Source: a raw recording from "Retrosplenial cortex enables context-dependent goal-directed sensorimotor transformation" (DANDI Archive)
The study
Thirsty head-fixed mice learn to lick for water within 1 s of a 3 ms deflection of one whisker, but only while one of two background noises plays; licking after a 10 ms tone is always rewarded. The authors ask how context changes the flow of cortical activity from sensation to movement.

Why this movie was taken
It is one of many sessions, not chosen for what it shows. Awake mouse RD054; left dorsal cortex through cleared skull, widefield; single cells not resolved. GCaMP6f in layer 2/3 excitatory neurons (line inferred): brighter means more population calcium, but blood volume and movement also alter brightness. One dF/F panel, -1.3% (black) to +3.6% (white). Anterior right, lateral up, midline along bottom; top right corner is outside the brain. 200 frames, 0-29.85 s, each averaging 15 raw frames (0.15 s), so faster order is lost. Brown noise (whisker rewarded): whisker 2.9 s, first lick ~3.2 s, water; tone 15.3 s, first lick ~15.6 s, water. Other movements unlisted. Approximate atlas positions (x from left, y from top, %): whisker S1 (36,42), whisker S2 (34,26), auditory (26,18), tongue/jaw S1 (61,41), tongue/jaw M1 (74,52), anterolateral motor (80,66), whisker M1/M2 (70,81), retrosplenial (43,90).

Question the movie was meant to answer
Does brightness change around the whisker and tone trials, where and when, and does it change at other times?

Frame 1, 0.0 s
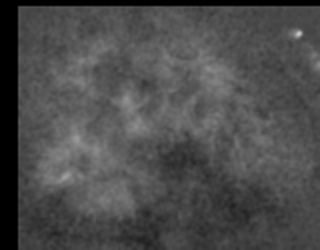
The left dorsal cortex of an awake mouse is being read through GCaMP6f in layer 2/3 excitatory neurons, whose calcium rises when they fire, so each patch reports a local population rather than single cells. Normally a whisker deflection reaches whisker S1 through brainstem and thalamus within tens of milliseconds. S1 excites whisker S2 and whisker motor cortex, while licking engages tongue/jaw sensory and motor areas and anterolateral motor cortex. Brown noise makes the whisker touch worth a lick, so the coming whisker and tone trials probe how two sensory inputs lead to the same action. At 0.15 s per frame, much of that order will blur together.

Before either stimulus, the cortex is near baseline but not uniform. Whisker S1, a lateral patch near tongue/jaw S1 and posterior cortex (probably visual areas) sit slightly above their surroundings, whereas whisker M1/M2, the midline side of retrosplenial cortex and a central medial zone, perhaps limb cortex, sit lower. These weak differences probably reflect ongoing spontaneous activity or small movements, since awake cortex is rarely silent, although blood volume could contribute. No area shows a strong, focal response, which makes this a usable but imperfect reference.

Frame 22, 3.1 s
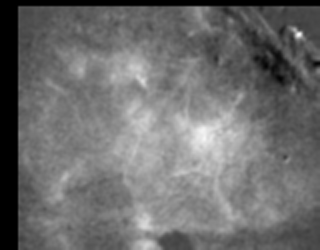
The cortex passes from fluctuating spontaneous activity, through a modest touch response, into a broad movement-related state as the mouse turns the whisker touch into a lick. Before the touch, whisker S1 rises strongly near 0.6 s. At 1.5 s a patch near auditory cortex flares while probable visual cortex drops into a local hole that refills by 1.8 s, and a wider band across somatosensory cortex follows at 2.1 s. Self-generated whisking or body movement could drive the rises, so the baseline is far from silent.

Whisker S1 is raised again at 2.5 s but is falling when the touch comes. At 3.0 s its medial part and a spot near whisker S2 rise together within one frame, by 0.6-0.8% against about 0.4% cortex-wide, before vessels sharpen. That fits the paired S1 and S2 response to a whisker deflection seen in other mice (PMC8285666), although ongoing activity makes it hard to size. By 3.1 s the S2 patch has grown and the strongest signal lies between tongue/jaw S1 and tongue/jaw M1, slightly medial, possibly including forelimb cortex, suggesting preparation or execution of licking and associated body movement. Sharp vessel outlines and the dark anterolateral edge indicate brain movement, so those edges, and probably the paired bright and dark midline spots near retrosplenial cortex, are not reliable neural signals.

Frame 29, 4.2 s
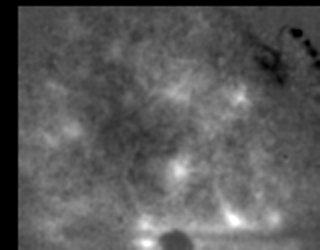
The reward lick recruits a brief orofacial and forelimb sensorimotor state, and sensation of movement probably drives much of it. Just after the first lick, two foci medial to tongue/jaw S1 flare, merge into a saturated band by 3.5 s, then fade. By mapped limb coordinates (PMC10097678), the posterior focus lies near forelimb S1 and its adjoining motor cortex, while the anterior one lies between forelimb S1 and tongue/jaw M1. Licking, paw or bracing movements and their feedback could therefore all contribute. The anterior focus fades first, leaving the posterior one at 4.2 s.

Patches near whisker S2 and auditory cortex outlast the touch but are gone by 3.9 s, while whisker S1 falls below its surroundings. Reduced firing or rising blood volume could cause that dip. Posterior cortex, perhaps visual, stays raised as the peak subsides.

Medial frontal cortex beside whisker M1/M2 stays bright longer, in step with the midline spots. In GFP mice, which carry no calcium reporter, most licks brighten the same medial strip by 1-2%, so vessels and brain displacement explain most of this signal. Those mice mostly lack strong soft foci like the lick pair here, which supports neural firing at the foci.

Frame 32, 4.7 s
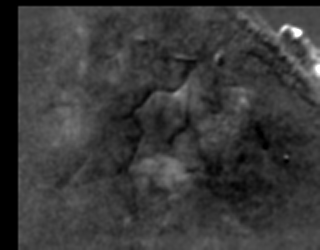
The sensorimotor burst after the lick is winding down, and a vessel-lined low spreads over frontal cortex while forelimb cortex is still active. The medial frontal signal weakens at 4.3 s and has nearly gone by 4.5 s, just as the anterolateral brain edge flips from dark to bright and the midline spots shrink, so its loss mainly marks the brain shifting back. A broad motor zone is below baseline by 4.7 s, with dark vessel outlines. GFP mice develop a similar vessel-lined frontal low about 1.2-2 s after a lick, so blood volume, which absorbs more light after activity, is the likeliest cause here and the dip need not mean inhibition.

The focus in probable forelimb S1 broadens until 4.5 s, then dims while spreading posteriorly toward hindlimb S1, as if body-movement feedback continues. A faint patch lateral to tongue/jaw M1 persists, compatible with continued licking, and posterior, perhaps visual, cortex stays slightly raised.

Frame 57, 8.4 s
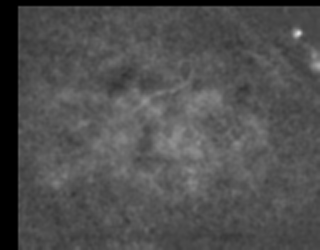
The cortex leaves the post-lick burst through alternating falls and rises rather than a smooth decay. By 5.3 s the forelimb focus is gone, and a wide zone from limb cortex into frontal motor cortex drops off the bottom of the scale. Its dark vessel branches and its timing, about 2 s after the lick, match the low that follows licks in GFP mice, so blood volume probably explains much of it. By 5.5 s the low reaches, with soft edges, into whisker S1 and probable visual cortex, and both rebound by about 1% in a single frame at 5.7 s.

A second low forms from 6.4 s and is widest at 6.8 s, running from tongue/jaw cortex through limb cortex into whisker S1. It develops within about 0.3 s and lacks the earlier vessel branches. Changes this fast exceed those in still periods in GFP mice, so populations probably also fall silent together, as in the slow fluctuations of quiet wakefulness (PMC6331430).

Patches near auditory cortex and whisker S2 rise from 5.8 to 7.4 s without a tone and stay bright through the second low, so this is probably spontaneous or movement-related activity. Cortex between forelimb S1 and tongue/jaw M1 recovers by 7.2 s and leads a patchy sensorimotor rise at 7.8 s, which fades by 8.4 s. An unrecorded movement could drive it, or a rebound from the dip.

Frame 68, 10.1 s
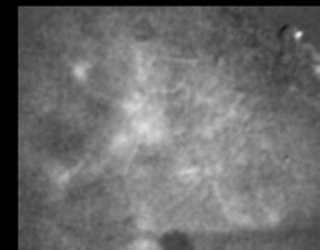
Whisker somatosensory cortex is firing in a sustained episode between trials, with no experimenter-delivered whisker touch, and at 10.1 s this grows into a wide sensorimotor event. Whisker S1 and its medial neighbour brighten by 8.7 s, along with a patch near tongue/jaw cortex. From 9.3 s the focus sits at the medial edge of whisker S1, perhaps reaching limb or trunk cortex, and outlasts repeated swings in the surrounding tissue. Self-generated whisking is a plausible driver, since whisker contact and whisker motion both excite S1, but internally generated activity could look the same.

Medial frontal and retrosplenial cortex stay low, deepening at 9.0 and 9.8 s, so the activation is not simply global. Then the focus strengthens, a spot between auditory cortex and whisker S1 lights up, and signal spreads over sensorimotor cortex within about 0.3 s. The mouse has probably begun moving its body: vessels and the anterolateral edge sharpen and the midline bright-dark pair returns with a medial frontal rise. GFP mice show that same medial pattern when they lick, so displacement and vessels explain the medial part of this jump better than firing does.

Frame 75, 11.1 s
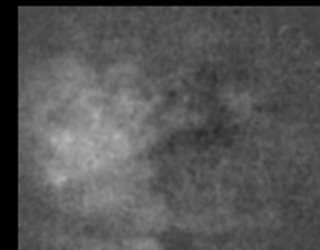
The between-trial event peaks as a broad sensorimotor state, then fades from front to back, much as the post-lick burst did. At 10.2 s, tongue/jaw cortex and its border with forelimb S1 join the focus medial to whisker S1, and a separate spot nearer the midline, where hindlimb S1 is mapped (PMC10097678), peaks by 10.4 s. Sharp vessels and the dark anterolateral edge show brain motion is greatest at 10.2 s, but the foci outlast it, so neural firing is likely. A spontaneous body movement would explain this; unlisted licking is possible.

Frontal cortex drops out between 10.5 and 10.8 s, while a band from whisker S1 toward limb cortex lingers. By 11.1 s that band has faded and posterior, probably visual, cortex and posterior whisker S1 are raised. Movement-linked arousal or visual feedback might drive this posterior rise. However, GFP mice also pair a darkening front with a brightening back about 1 s after licking, so blood flow could add to both the gradient and the rise. A darker strip now crosses the forelimb and tongue/jaw border, active at 10.2 s, through reduced firing, delayed blood volume or both.

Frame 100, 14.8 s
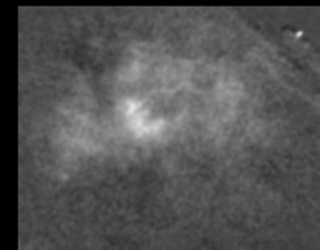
Before the tone, activity in this cortex moves from posterior areas to whisker somatosensory cortex, with no delivered stimulus to drive it. Probable visual cortex falls abruptly into a well-defined hole at 11.7 s while tissue around whisker S1 and S2 brightens, then exceeds its earlier level by 12.3 s. Such a quick, local reversal is hard to explain by blood volume alone; populations there probably pause and resume firing together. It also weakens my link between the posterior rise and movement, since vessels and the brain edge stay indistinct at 12.3 s.

Between 12.9 and 13.7 s that posterior signal drops, and a vessel-lined pattern and sharp anterolateral edge appear and persist, so the mouse has probably moved or changed posture. Whisker S1 strengthens by 14.3 s, and at 14.8 s a bright crescent runs from whisker S1 to its anteromedial border. Self-generated whisking is a plausible cause. Auditory cortex is near or below its surroundings, so the tone will reach a quiet auditory area within an already active cortex.

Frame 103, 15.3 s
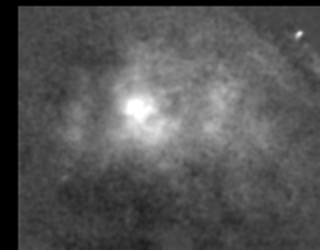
Whisker S1 fires a strong, focal burst in the first 0.15 s after the tone, growing out of the episode already under way. Its focus and the crescent toward its anteromedial border hold fairly steady until 15.2 s, then the focus climbs from about 3% to saturation within one frame. Vessel outlines fade over the same interval, so brain displacement is an unlikely cause. Self-generated whisking or whisker contact is plausible. In other mice, tones trigger whisking after 67-100 ms (PMC13326863), so a tone-triggered whisker movement could only just reach this frame.

Auditory cortex stays near or below its surroundings, so no tone response is visible yet. Tissue around tongue/jaw S1 is already modestly raised by 15.0 s, before the tone, so it cannot be a tone-evoked lick command; face movement may drive it. Retrosplenial and neighbouring posteromedial cortex darken slightly at 15.3 s. The change is small enough for reduced firing, blood volume or a slight shift of the brain to explain it.

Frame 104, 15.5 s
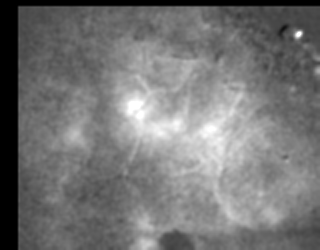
The cortex moves within one frame from a whisker-S1 burst to a broad sensorimotor state, probably as the mouse launches its response to the tone. The first lick registers around 15.6 s, so tongue and jaw movement, with body bracing, could already be under way. A focus medial to tongue/jaw S1, between tongue/jaw M1 and forelimb S1, brightens most clearly, and signal spreads into motor cortex. This resembles the whisker trial near its lick, consistent with two sensory cues converging on one action, though shared movement feedback would give the same match.

Whisker S1 stays bright and its anteromedial crescent breaks into foci, so whisking probably continues. Auditory cortex rises no more than its surroundings; a brief or small tone response could be missed.

Posteromedial cortex recovers from its dip, but bright vessel outlines and the returning midline bright-dark pair show brain displacement. The widespread rise is therefore only partly neural, and least so in medial frontal cortex, which brightens with licking in GFP mice too.

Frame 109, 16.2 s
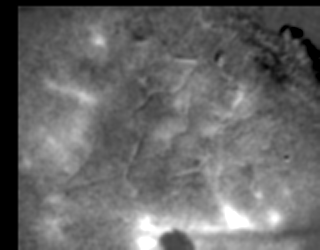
The first lick accompanies a brief burst through forelimb and face sensorimotor cortex, as activity passes from whisker S1 to areas tied to the movement itself. At 15.6 s whisker S1 loses its focus, while cortex between forelimb S1 and tongue/jaw M1 saturates and a second focus appears, probably in forelimb S1. The burst peaks at 15.8 s, shrinks to the anterior focus by 15.9 s and is nearly gone at 16.2 s. Licking, bracing and their sensory feedback would explain this, and the whisker trial recruited the same pair of foci around its lick.

Auditory cortex climbs to about 1.8% by 15.8 s, more than around the whisker-trial lick. It rises only after the first 0.15 s and alongside most of the cortex, so sound, licking and displacement cannot be separated. A small spot near auditory cortex at 16.2 s comes too late to be a simple response to the 10 ms tone. Whisker S1 falls below its surroundings again, while posterior, probably visual, cortex rises with the peak.

Brain displacement grows as the burst fades, which supports a neural burst. The sharp-edged midline and medial frontal signals persist and also appear when GFP mice lick, so they are largely vessel or motion effects.

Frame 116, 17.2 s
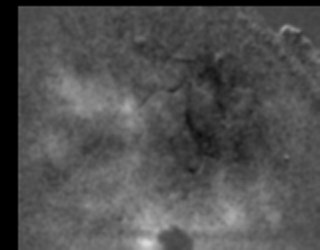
The sensorimotor burst ends with frontal cortex dimming first again, and whisker S1 reactivates as limb and face cortex fall quiet. A diffuse signal over limb and tongue/jaw cortex lingers at 16.5 s. By 16.8 s frontal and anterior sensorimotor cortex have dimmed, while a focus appears in whisker S1 and another medially, in or just behind probable forelimb S1. A focus in nearly the same place was also last to fade in the whisker trial, about 1.2 s after the lick, so similar late body-movement feedback may follow both rewards. The medial focus has gone by 17.1 s. The whisker S1 activity extends posterolaterally toward auditory cortex, suggesting renewed whisking or spontaneous activity as the lick-related movement subsides.

Probable forelimb S1 and neighbouring tongue/jaw cortex sink well below baseline by 17.2 s. The darkest strips follow vessels in tissue that brightened strongly about 1.4 s earlier, and GFP mice show the same vessel-lined low at this delay, so blood volume is a good explanation here, perhaps with reduced firing.

Medial frontal signal survives at 16.4 s though vessel outlines fade, drops as the brain edge flips to bright, and returns as a soft patch. GFP mice also hold a medial signal for a second or more after a lick, so its persistence is not evidence of firing.

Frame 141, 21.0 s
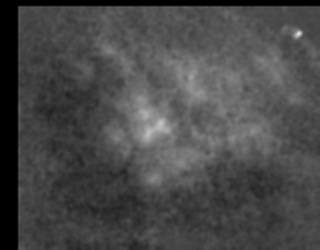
Limb and face cortex recovers from its post-lick low as the low itself shifts backward, and sensorimotor areas then become active with no delivered stimulus. Posterior, probably visual, cortex meanwhile drops into a separate hole at 17.7 s, recovers by 18.2 s and brightens well above baseline by 18.6 s. So local a reversal is easier to explain by populations pausing and resuming firing than by blood volume. The vessel-lined trough over forelimb and tongue/jaw cortex persists to 18.5 s, then gives way by 19.2 s to a patch at the medial edge of whisker S1. By 20.4 s it lies between lateral whisker S1, S2 and auditory cortex. Delayed blood volume could follow the earlier sequence, since whisker S1 was active at 17.2 s, but a spreading lull in firing is also possible once vessels fade.

Tongue/jaw cortex rises from 19.8 s and forms two foci by 20.4 s. By 21.0 s the strongest signal is at the medial border of whisker S1, as in the earlier between-trial event, perhaps with whisking or body movement.

The medial frontal patch and midline pair stay fixed until 20.4 s, then vanish together as the brain edge changes, which fits displacement or vessels rather than firing.

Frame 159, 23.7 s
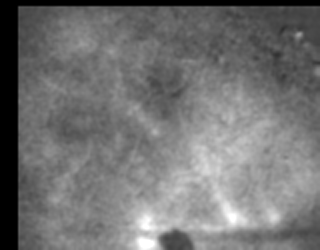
The cortex passes from intermittent whisker-S1 activity into a nearly cortex-wide active state, again with no delivered stimulus. The focus at the medial border of whisker S1 fades by 21.5 s and returns by 21.9 s. At 22.4 s probable visual cortex drops into a hole, as at 11.7 s, and recovers within half a second, so a shared pause in firing is likelier than blood volume alone.

At 22.5-22.7 s a band from whisker S1 to probable forelimb S1 brightens briefly, and by 22.8 s whisker S1 and a patch posterior to it remain active within a broad, weak sensorimotor rise. Vessels are still indistinct, which supports neural firing. At 23.3 s a saturated spot between auditory cortex and whisker S2 flares without a tone and is gone by 23.7 s. The rise now favours frontal motor cortex rather than a limb focus. Arousal with spontaneous movement is a plausible cause. The returning midline pair, medial frontal patch and branching streaks match those seen when GFP mice lick, so the strongest medial signals at 23.7 s are not reliable firing.

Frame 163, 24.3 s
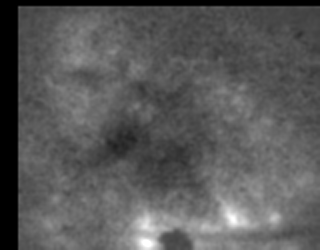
The active state ends with somatosensory cortex dropping out before motor cortex, unlike the front-to-back fading after both licks and the earlier between-trial event. Lateral motor cortex peaks at 23.9 s, while tissue between whisker S1 and tongue/jaw S1 is already low. A second low forms at the medial border of whisker S1 at 24.0 s and deepens, then limb cortex beside it falls, leaving a broad trough by 24.3 s. Motor cortex fades but stays higher than this trough, perhaps because movement-related drive lasts longer there.

Blood volume could contribute, since somatosensory cortex rose just over a second earlier. The trough's quick growth and soft, vessel-free outline suggest that populations also stop firing together.

A small spot between auditory cortex and whisker S2 flares at 24.0-24.1 s without a tone, so its earlier flare was not unique. The midline and medial frontal signals persist as the brain edge blurs and cortex dims, still favouring a vessel or displacement effect.

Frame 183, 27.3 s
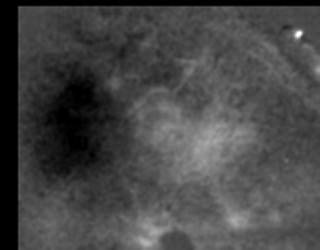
Tongue/jaw S1 and anterolateral motor cortex fire together with no delivered stimulus, in what is probably a spontaneous lick or jaw movement. At 25.4 s, posterior, probably visual, cortex and small foci around whisker S1 are active, while tongue/jaw S1 lies in a dark hole. Tongue/jaw S1 and anterolateral motor cortex rise moderately together at 25.5 s, dip, then flash at 25.8 s, when tongue/jaw S1 saturates and whisker S1 has dropped. The flash fills a single frame, losing more than half its strength in tongue/jaw S1 by 26.0 s, so it reports a very brief volley. The rewarded licks instead peaked medial to tongue/jaw S1, toward forelimb cortex, so body movement probably added much of their signal. By 26.3 s a dark arc spans whisker S1 and tongue/jaw S1.

Posterior cortex then falls off the scale by 26.9 s, with the low reaching into whisker S1. Whisker S1 largely recovers by 27.3 s but posterior cortex does not, so this low outlasts the earlier holes. A shared pause in firing best explains its abrupt onset; delayed blood volume may prolong it. Cortex at and around probable forelimb S1 now rises, perhaps with body movement, as the sharpened brain edge suggests.

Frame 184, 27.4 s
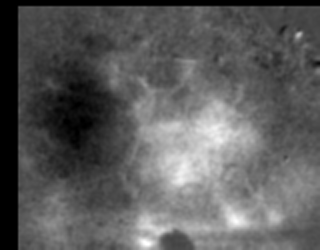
Limb sensorimotor cortex is recruited abruptly, probably because the mouse makes a spontaneous body movement. The rise that began at 27.3 s strengthens sharply within one frame into two foci, one in probable forelimb S1 and one anterior to it, toward tongue/jaw M1. A weaker band extends to the medial border of whisker S1. This paired pattern lies within a few tenths of a millimetre of the foci after both rewarded licks, yet no stimulus was delivered and no rewarded lick is due. That supports body movement and its feedback as major drivers of those bursts too, although an unlisted lick remains possible.

Probable visual cortex stays in its deep low, recovering only slightly at the posteromedial margin. Limb cortex can therefore activate without an immediate posterior rise, so the two are not tightly coupled.

The brain has probably shifted, since vessels and the anterolateral edge sharpen. Displacement could account for the brighter midline pair and medial frontal spots, but less easily for the broad, soft limb foci.

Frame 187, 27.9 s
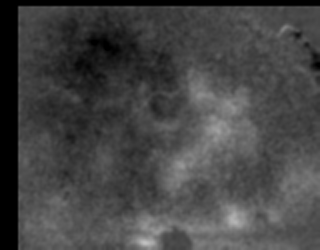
Limb sensorimotor cortex stops firing strongly soon after its recruitment, as expected if a short body movement ends. Probable forelimb S1 dims first, at 27.6 s, while the focus anterior to it, toward tongue/jaw M1, holds its strength for that frame. By 27.8 s the band at the medial border of whisker S1 has largely gone, and at 27.9 s only a weak oblique strip links the two foci and reaches toward tongue/jaw S1. The indicator takes time to dim after spiking stops, so firing probably fell even faster. This collapse does not run front to back, so that earlier sequence is not a fixed rule.

The posterior low moves laterally: probable visual cortex partly recovers as auditory cortex and tissue near whisker S2 sink, and whisker S1 dims too. The low's soft outline and quick relocation suggest a travelling lull in firing, though delayed blood volume could contribute.

The brain edge grows more distorted as the limb foci fade, so displacement alone poorly explains that burst.

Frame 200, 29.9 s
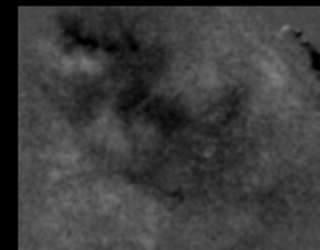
The anterior part of the limb burst swings from firing to a deep low, while cortex near the auditory area becomes active without a tone. The limb strip vanishes by 28.2 s, and by 28.8 s the zone between forelimb S1 and tongue/jaw M1 is among the darkest, within a trough reaching posteriorly through whisker S1. This low, with branching edges at its core, follows the burst by about 1.4 s, as after the tone lick and as after licks in GFP mice, so delayed blood volume is likely. Yet the posterior focus in probable forelimb S1, equally strong in the burst, stays near baseline while less active whisker S1 sinks, so reduced firing or uneven vessel supply must also shape the low. It then shrinks and retreats toward whisker S1.

Cortex between the auditory area and whisker S2 goes from low to bright by 28.8-29.0 s, perhaps as a spontaneous rebound, then darkens along its lateral side at 29.9 s.

The midline pair and medial frontal spot fade while the brain edge stays dark, so that edge is an imperfect guide to displacement.

Both trials were accompanied by activity, but comparable episodes between them mean that single trials cannot isolate touch, tone and movement.

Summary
Sensory cortex turns touch or sound into firing that can recruit motor cortex, while the resulting movement sends feedback to the same areas. GCaMP6f reports this population firing, mixed here with blood volume and brain displacement. Cortex was already fluctuating before the touch, with whisker S1 rising near 0.6 s and again at 2.5 s. Just after the touch (3.0 s), whisker S1 and a spot near whisker S2 rose modestly together. Around the first lick (3.1-3.5 s) two foci brightened, one in probable forelimb S1 and one between it and tongue/jaw M1. A vessel-lined low followed by 4.7 s, as it does in GFP mice after licks. A comparable sensorimotor event arose between trials (10.1-10.8 s). Whisker S1 became active from 14.3 s and saturated at 15.3 s. Activity then spread to the same two foci and motor cortex (15.5-15.8 s), followed by another vessel-lined low at 17.2 s. Broad activity near 23.7 s, a tongue/jaw flash at 25.8 s and a limb burst at 27.4 s arose without delivered stimuli.

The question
Yes for whether, where and when; the cause remains open. Brightness changes around both trials: in whisker S1 and near S2 at 3.0 s, then at the forelimb and orofacial foci (3.1-4.2 s), and in whisker S1, then limb, face and motor cortex, around the tone (15.3-15.8 s). It also clearly changes at other times, including 10.1, 23.7, 25.8 and 27.4 s. The movie does not show how much the stimuli caused. Whisker S1 was active before both stimuli, and licking began within about two frames of each. Auditory cortex rose after the tone, but only after the first 0.15 s and along with most of the cortex. Midline and medial frontal signals are unreliable, because GFP mice show them during licking. One trial of each type, both in brown noise, cannot reveal an effect of context.

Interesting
1. The same two foci mark both lick bursts and recur at 27.4 s without a rewarded lick, whereas tongue/jaw S1 and anterolateral motor cortex flash more separately at 25.8 s. Mapped coordinates (PMC10097678) place the posterior focus near forelimb S1 and the anterior one at its border with tongue/jaw M1. Paw movement or bracing may therefore drive much of the lick-related signal. Moderate confidence in the pattern, lower in the area names. Test: align many trials to paw, jaw and tongue video, and map limb cortex by touch.

2. Probable visual cortex darkens abruptly at 1.5, 11.7, 17.7, 22.4 and 26.9 s, each time but the last recovering within about 0.6 s. Its fastest falls exceed anything in still periods in two GFP mice, so populations may pause firing together. Moderate confidence in pauses over blood volume, low in their cause. Test: image with a calcium-insensitive control wavelength while recording spikes and pupil size.

3. Whisker S1 saturates in the first 0.15 s after the tone while auditory cortex stays quiet. Sound can trigger whisking after 67-100 ms in other mice (PMC13326863), or ongoing whisking may coincide with the tone. Low confidence, from one trial. Test: analyse unaveraged frames with whisker video over many tones, including unrewarded tones that evoke no lick.

